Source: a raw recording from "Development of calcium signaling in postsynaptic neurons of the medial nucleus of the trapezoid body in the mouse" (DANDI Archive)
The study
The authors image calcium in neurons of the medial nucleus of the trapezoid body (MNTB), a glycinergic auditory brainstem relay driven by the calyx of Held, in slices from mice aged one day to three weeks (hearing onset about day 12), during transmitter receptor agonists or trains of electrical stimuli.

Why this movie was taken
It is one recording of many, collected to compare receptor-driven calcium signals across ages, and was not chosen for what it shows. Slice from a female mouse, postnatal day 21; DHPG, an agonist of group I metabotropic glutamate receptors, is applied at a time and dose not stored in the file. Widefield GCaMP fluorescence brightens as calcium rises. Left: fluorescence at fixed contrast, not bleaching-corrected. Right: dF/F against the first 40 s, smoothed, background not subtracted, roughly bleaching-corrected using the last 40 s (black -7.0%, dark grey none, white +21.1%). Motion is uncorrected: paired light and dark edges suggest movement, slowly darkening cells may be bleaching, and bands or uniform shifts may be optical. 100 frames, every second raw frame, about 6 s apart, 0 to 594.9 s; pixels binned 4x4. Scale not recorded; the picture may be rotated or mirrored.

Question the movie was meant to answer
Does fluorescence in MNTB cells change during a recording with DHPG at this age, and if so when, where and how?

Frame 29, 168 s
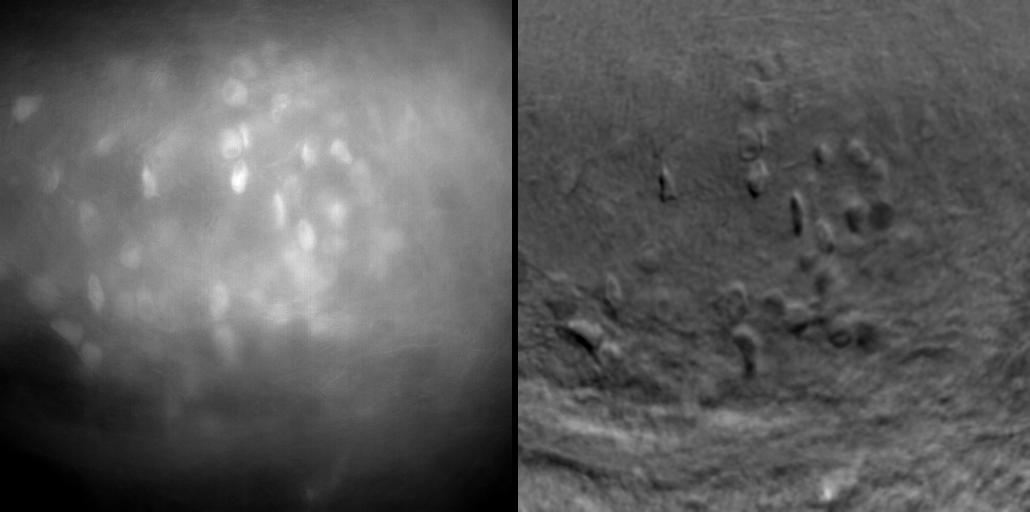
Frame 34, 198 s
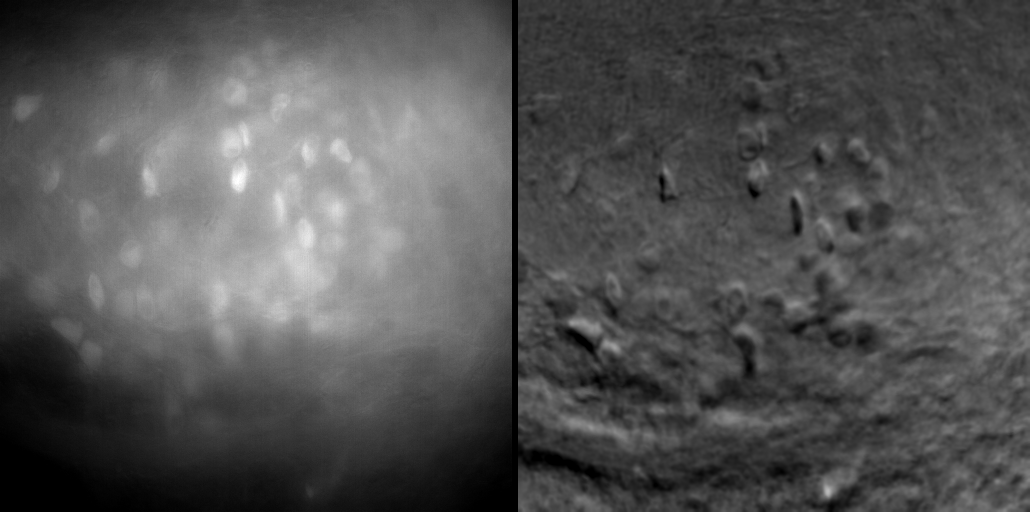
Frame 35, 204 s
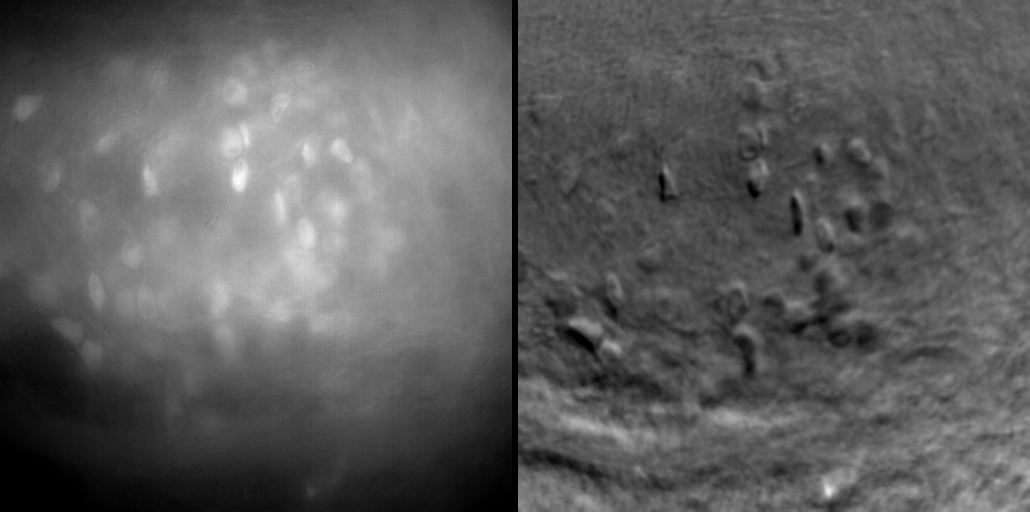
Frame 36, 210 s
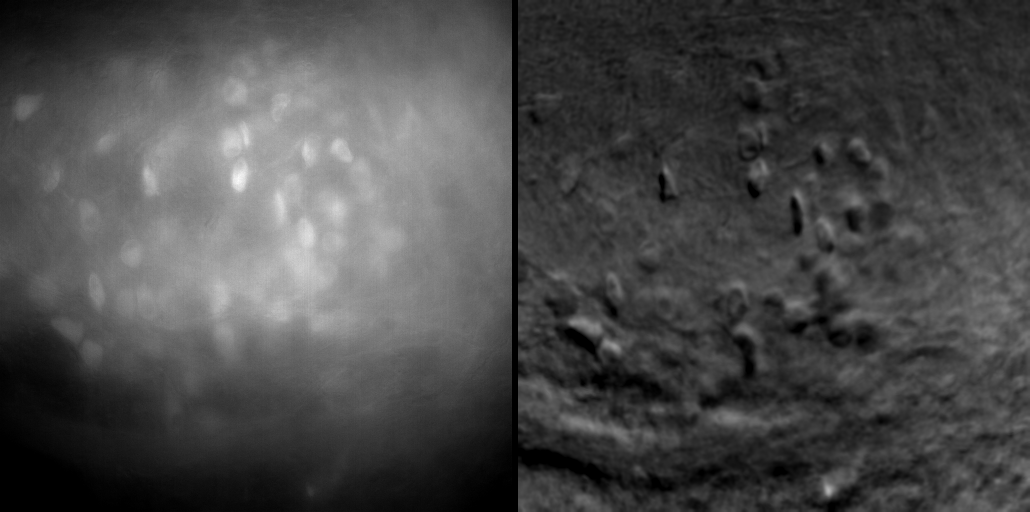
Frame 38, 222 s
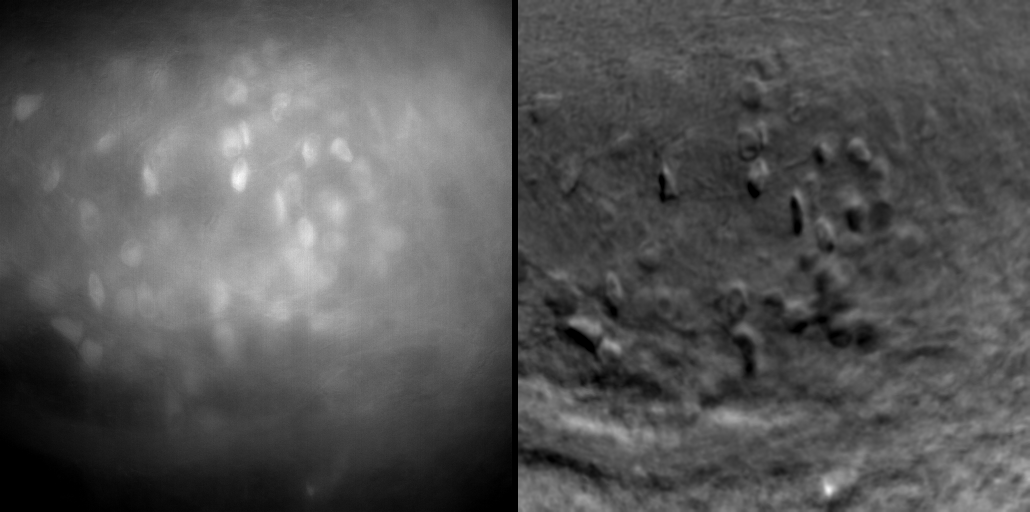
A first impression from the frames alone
Two neighbouring profiles brighten together and then decay slowly. By my frame-by-frame notes, both switch on between 168 and 174 s, peak near 1.5% and 0.7% above their surroundings at about 180 s, and return to baseline by about 240 s, with no dark partner edge. The contact sheets are too coarse to confirm the amplitudes. Inference: the kinetics suit a small calcium transient. The shared onset could mean two parts of one cell, gap-junction-coupled glia, or neurons with a common input. A sparse DHPG response is possible but the application time is unknown.

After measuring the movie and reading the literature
Two neighbouring cells briefly brighten together
In one brain slice from a three-week-old mouse, in a recording with a glutamate-receptor drug, two neighbouring faint cell-sized bodies brightened by about one per cent within the same six seconds and faded over about a minute, but whether the drug caused it, or the two are linked, was not tested.

Mouse MNTB neurons lose most of their calcium response to group I mGluR agonists by three weeks. In one P21 DHPG recording, two faint neighbouring bodies brighten together. The observation is confirmed as a single event: two bodies in one slice. Its cause is untested, because drug time is not stored and no vehicle, blocker or marker is available for this slice.

After registration and ring subtraction the wedge rises 1.38% and the elongated body 0.89%, mostly between 168 and 174 s, then decay with time constants of 28 and 24 s. Discs placed without the event mask also rise at all nine offsets; the amplitude changes by about a third with how the display gamma is decoded. Drift is real, but a simulated half-pixel shift gives at most 0.05% and 0.19%, and blur lowers both. Of the 50 brightest bodies only the wedge shows the rise. Whole-frame light does rise about 1.4% in the same step; the ring removes it. The elongated body is the weaker of the two.

Could processing have made it? Taking every second frame can hide lag but not create a rise. Binning and blur can hide a link between bodies. Bleaching correction is not the cause, because the uncorrected panel shows it. Compression is unlikely to give two soma-shaped changes with smooth decays, but raw frames were not checked.

Two soma-like outlines with a clear dip between them, and GlyT2-Cre labelling, favour two neurons over one cell or glia. The nearest paper I opened is the source: it gives 200 µM DHPG for 3 min and reports a P21 mean of 1.7 ± 0.4% (N = 12), averaged over in-focus cells. A response near 1% in two cells fits that remnant. On timing, 20 of 39 AMPA onsets in the same animal fall at frames 28-41, and a P8 DHPG field brightens from frame 25, though that may be optical.

Against a drug effect, 14 of 60 bodies in another P21 DHPG movie rise at scattered times from frame 7. Against linkage, 0 of 5 other movies shows neighbouring simultaneous rises above shuffled times, and the excess in the main movie rests largely on start-of-movie drift. A bath drug reaching neighbours within 6 s needs no coupling.

What is left as new is one example of a known small response. I give DHPG about 50%, spontaneous or shared drive 33%, and linked mGluR-responsive neighbours 6%. Raw 3 s frames, drug timing, and vehicle and mGluR1/5-blocker slices would decide it.

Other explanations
1. Spontaneous transients, or shared synaptic drive, not caused by DHPG (about 33%). For: 14 of 60 bodies in rec_16244199 rise at scattered times from frame 7 to 40. Against: only one such clean event here, when drug is plausibly present.

2. Two parts of one cell (about 8%). For: onset within the same frame. Against: two soma-like outlines with a dip between; blur could hide a link.

3. Motion, focus, illumination or compression (about 6%). For: drift, and a 1.4% global light rise at the same frame. Against: simulated motion and blur are too small, the ring removes uniform light, and 49 of 50 bright bodies show no comparable rise. The wedge is safer than the elongated body.

4. Coupled glia (about 3%). For: glia can respond to group I mGluR agonists (established knowledge). Against: GlyT2-Cre labelling and body size of about 19-25 µm including blur at an inferred 0.65 µm/px. No marker was tested.

A trigger from the dimming body was considered and rejected: it is clear only from frame 31, after the pair, and about 210 px away.

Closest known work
PMC13679670 (opened, source paper) is the nearest. Same: DHPG, MNTB neurons, GCaMP6f, P21, small mean response, mGluR1/5 blockers tested. Different: slice means of in-focus cells. Left as new: one example in which a response of that size sits in two faint neighbours with onset in the same frame.

PMC9304775 (opened, passages only): MNTB single-cell RNA-seq; my search terms returned only a passage on visual-cortex astrocyte gap junctions, nothing on coupling of these neurons.

PMC7689866 (abstract only, not opened): one-to-one calyx connection with a principal neuron; it does not test two cells driven by one input.

PMC13197447 (abstract only, not opened): non-calyceal inputs to MNTB neurons, a possible shared drive.

PMC7480246 (cited by the source): could not be opened.

Eight searches found no report of such a pair; absence from this open collection is weak evidence.

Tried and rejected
Phase correlation failed on a library argument; translation fitting replaced it. An unregistered detector was dominated by drift; a registered one followed. The jump at x 240, y 176, frame 16 was set aside because global light falls and other bodies jump the opposite way at frames 17-18. A fixed-threshold pair search gave an excess in the main movie (3 pairs against 0.63 shuffled, p 0.04; 13 against 6.44, p 0.035), but 2 of the 3 and 5 of the 13 lie at frames 4-5, where start-up drift is likely, so it is not evidence of linkage. The dimming body as trigger was rejected. Lag below 6 s was not measurable: only alternate raw frames are in the movie. The AMPA movie shows a different field, so the same cells could not be compared.

